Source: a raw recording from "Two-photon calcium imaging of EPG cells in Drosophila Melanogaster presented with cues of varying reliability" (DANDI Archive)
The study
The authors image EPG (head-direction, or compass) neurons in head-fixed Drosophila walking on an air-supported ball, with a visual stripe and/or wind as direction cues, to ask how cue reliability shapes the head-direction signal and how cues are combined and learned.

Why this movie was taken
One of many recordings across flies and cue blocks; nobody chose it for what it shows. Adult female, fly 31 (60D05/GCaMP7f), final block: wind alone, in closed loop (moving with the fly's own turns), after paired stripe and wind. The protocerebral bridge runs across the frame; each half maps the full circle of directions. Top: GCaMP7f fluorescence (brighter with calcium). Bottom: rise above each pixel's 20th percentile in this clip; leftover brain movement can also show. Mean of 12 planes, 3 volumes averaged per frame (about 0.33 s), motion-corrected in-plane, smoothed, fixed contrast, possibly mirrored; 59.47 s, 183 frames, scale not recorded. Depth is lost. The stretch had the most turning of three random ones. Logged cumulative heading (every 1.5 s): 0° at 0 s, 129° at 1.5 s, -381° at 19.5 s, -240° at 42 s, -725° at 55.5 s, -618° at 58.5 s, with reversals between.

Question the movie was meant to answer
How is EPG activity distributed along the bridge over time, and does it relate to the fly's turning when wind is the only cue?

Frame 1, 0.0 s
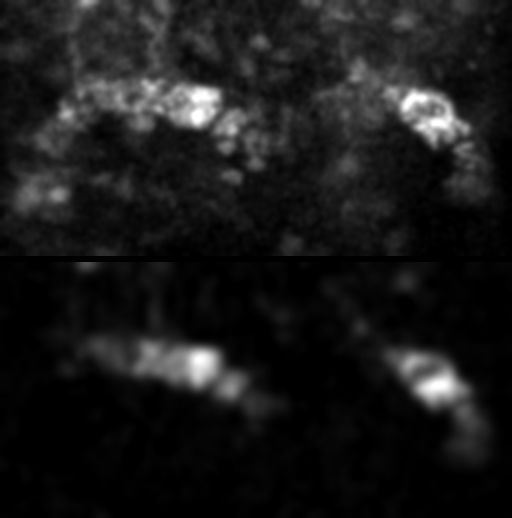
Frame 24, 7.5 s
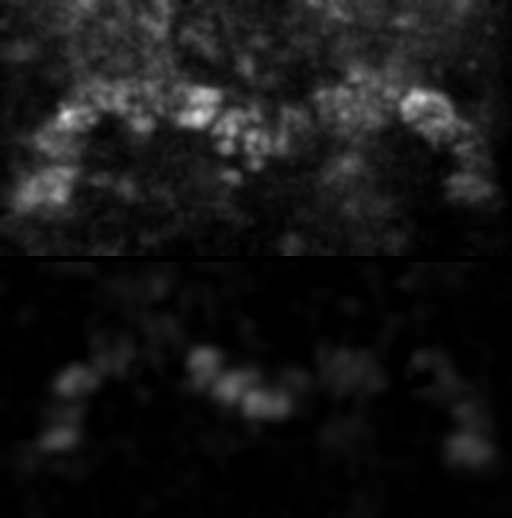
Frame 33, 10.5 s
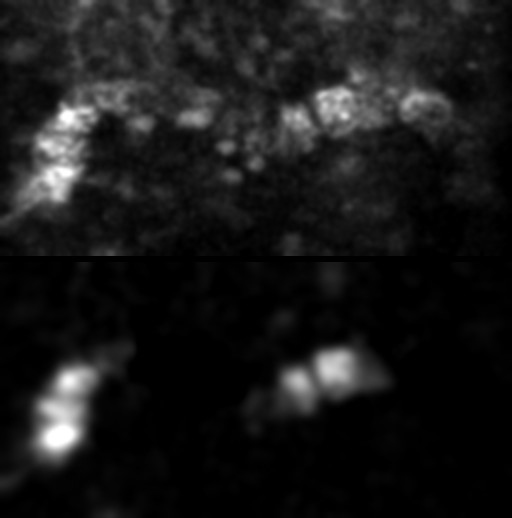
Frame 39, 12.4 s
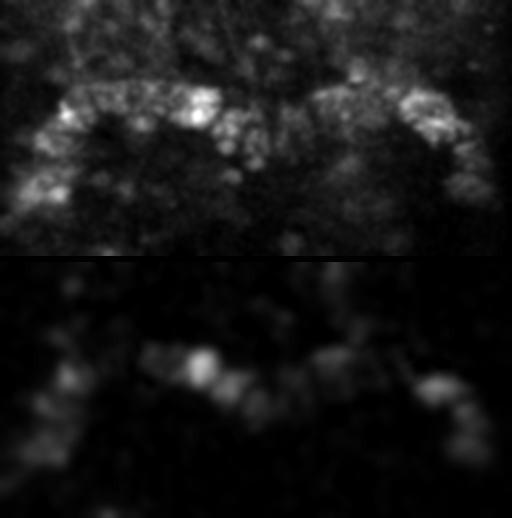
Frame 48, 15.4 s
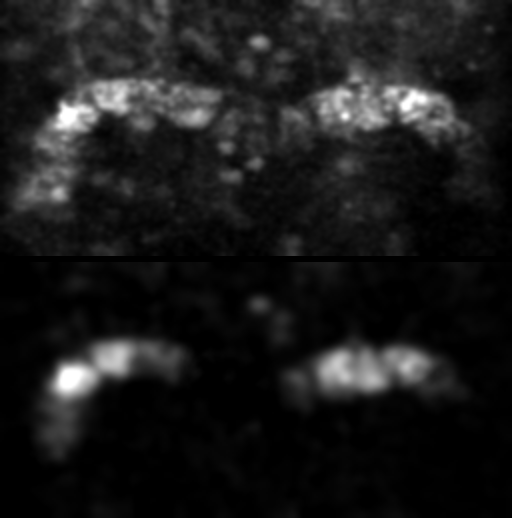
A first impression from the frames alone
One warped heading-to-bump map could explain both stalls and overshoots. Seen: the bump dwells mainly at two places, the first half's medial site (3.3-6.5, 23.5-31, 35-41, 54-57.5 s) and its lateral arm (9.5-11.8, 42.5-43.1, 49-52.6 s), and passes quickly between them. Notes show low apparent gain in the lateral arm (about 30 degrees of bump movement for about 140 degrees of turning) and gain above one in the middle (120 degrees for 34 at 21-22 s; 135 for 93 at 31-32 s). Inference: the map may be compressed over some headings and stretched over others, rather than stalls and overshoots being unrelated errors. Uneven wind sensitivity of the antennae across directions, or uneven ring-neuron weights learned during pairing, could create this. Unequal glomerulus spacing or brightness could also distort the measured position.

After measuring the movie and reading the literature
One warped compass map does not explain errors
In one minute from one fly steering by wind, the compass signal stalled and overshot, but in about 20 of 51 return visits to nearly the same direction it sat more than 60 degrees from where it had been, so a single fixed distorted map is not supported as the whole explanation, although a milder distortion could not be ruled out.

EPG neurons carry a bump of activity that should turn as the fly turns. The first reader saw it linger at two places on the bridge, stall in one and overshoot elsewhere, and proposed one warped map from heading to bump.

What cannot be tested comes first. Heading is known at 40 points in one minute of one fly, and no other fly's wind clip had enough turning to test a map. The full-rate log would be needed to separate a modest warp from lag and jumps.

The bump itself is measured well: after normalising each of 16 glomeruli, the two halves agree to about 8 degrees. The medial resting place is then largely a bright glomerulus plus the fly's own headings (38% of frames raw, 24% normalised, 33% predicted). The lateral arm remains over-occupied, 29% against 11%. The arm stall is clear on one of two passes, and one of two quoted overshoots holds. Of four crossings inspected, three show both places lit together, although 0.33 s averaging and indicator decay could blur a fast sweep into that.

A static map must give the same bump at the same heading. About 20 of 51 revisit pairs differed by more than 60 degrees. Some, at 18 and 34.5 s, follow fast turns and could be lag. The clearest conflict is near 276 degrees: bump 221-228 on three visits, 55 on one. Trained on half the clip, unit gain predicted the rest better than smooth warps, and the warp's benefit was ordinary against time-shifted surrogates (p=0.17-0.68).

Several results go the other way. Two-harmonic warps edge ahead in some 4- and 8-block tests. Gains by heading agreed between clip halves. A narrow flexible map wins if a 0.6 s lag is assumed (uncorrected). My tests miss about half of moderate warps. In this fly's paired stripe-and-wind block, one of two other blocks tested, a heading-dependent map clearly beats unit gain (p=0.012), though a plain gain above one over about 210 degrees would do the same.

Slow drift is not the answer within this clip: the last offset predicts the next bump worse than a fixed offset. I therefore infer, without having tested the cause, a roughly unit-gain compass with brief lags and jumps around one offset. Imperfect tracking of this broad kind is known: Turner-Evans et al. report shifts between bump and heading in darkness, and Vafidis et al. model sticking and diffusion. The source paper summarises such errors as offset variance; in the passages I read it tests no warped map.

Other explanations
1. One static warped map as the main cause (about 15%). For: heading-bin gains repeat across halves; lag-0.6 kernel result; excess arm dwell. Against: revisit conflicts, half-split prediction worse in every harmonic fit. Power is limited: imposed warps of amplitude 0.5 were detected in about half of simulations, 0.8 in 90-100% at realistic noise.

2. Modest warp plus jumps and lag (about 25%). For: paired block of the same fly, held-out error 0.327 to 0.213 with a kernel, p=0.012, the lowest 79 surrogates allow. Against: that advantage weakens at 0.6 s lag (p=0.088 for the narrowest kernel); only about 210 deg of heading was covered, so a plain gain above one fits too; the stripe block is inconsistent (kernel better in 4 and 8 blocks, p about 0.09-0.19, worse in half-splits).

3. Brightness or spacing artefact. Accounts for much of the medial dwell (38% to 24%); not for the arm dwell, first stall or jumps after normalisation.

4. Undersampled heading, calcium and averaging lag, or wind-motor delay. Explains the 21-22 s overshoot and perhaps the 18 and 34.5 s conflicts; not resolved. The paper gives about 0.4 s for a 120 deg nozzle move.

5. Slow offset drift. Contradicted here by the previous-offset test.

6. Fixed sticky sites in the attractor. Gain by bump position did not repeat across halves, on few samples.

RAW-DATA PROCESSING. Averaging 3 volumes (0.33 s) and GCaMP7f decay can make a fast sweep look like a cross-fade in one or two frames, so the 12.1 and 41.5 s cases are not proof of jumps; at 44.1-44.8 s both places stay lit over about three frames. Averaging 12 planes could unbalance glomerulus brightness, which normalisation addresses. The excerpt was picked as the most turning of three, which favours fast turns and lag errors.

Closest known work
Nearest: PMC5440168, Turner-Evans 2017 (opened, passages): EPG bump tracks turns in darkness with drift and larger low-frequency shifts from heading. Same: imperfect tracking of turns by the EPG bump. Differs: darkness, not wind; slow shifts rather than brief ones; no warped map in the passages.
PMC12321575 (opened, passages): same data; variable offset and plastic ring-neuron weights. Differs: no heading-dependent warp in what I read.
PMC9286743, Vafidis 2022 (opened, passages): model with discrete attractors, sticking at low turning speed, diffusion and side bias. Differs: simulation, not a heading-specific map.
PMC11349202 (opened, passages): modelled visual-scene to EPG mapping; no wind.
PMC10060160 (abstract opening only, not opened): mouse head-direction drift and reorientation.
Left as new: at most an untested, modest heading-dependent gain with wind. Searches 10, 23, 24, 26-29, 35 found no paper reporting one in flies.

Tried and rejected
Raw-fluorescence bump (halves disagree, SD 44.5 deg). Monotonic warps with one or two harmonics, regularised and not: lose in half-splits, small mixed margins in 4 and 8 blocks. Kernel maps over bandwidths, lags and block sizes with time-shifted surrogates: in the wind clip nominally significant only at 0.6 s lag with narrow kernels. Previous-offset (drift) prediction: worse than fixed offset. Comparing residuals by bump position across blocks: set aside, since sorting by a noisy measured bump makes a trend by itself; that script also stopped with an error on the stripe block. Gain by bump position: not repeatable across halves. My first draft named slow drift as part of the cause and said dropping 42-43.5 s gave the warp nothing; both were corrected.

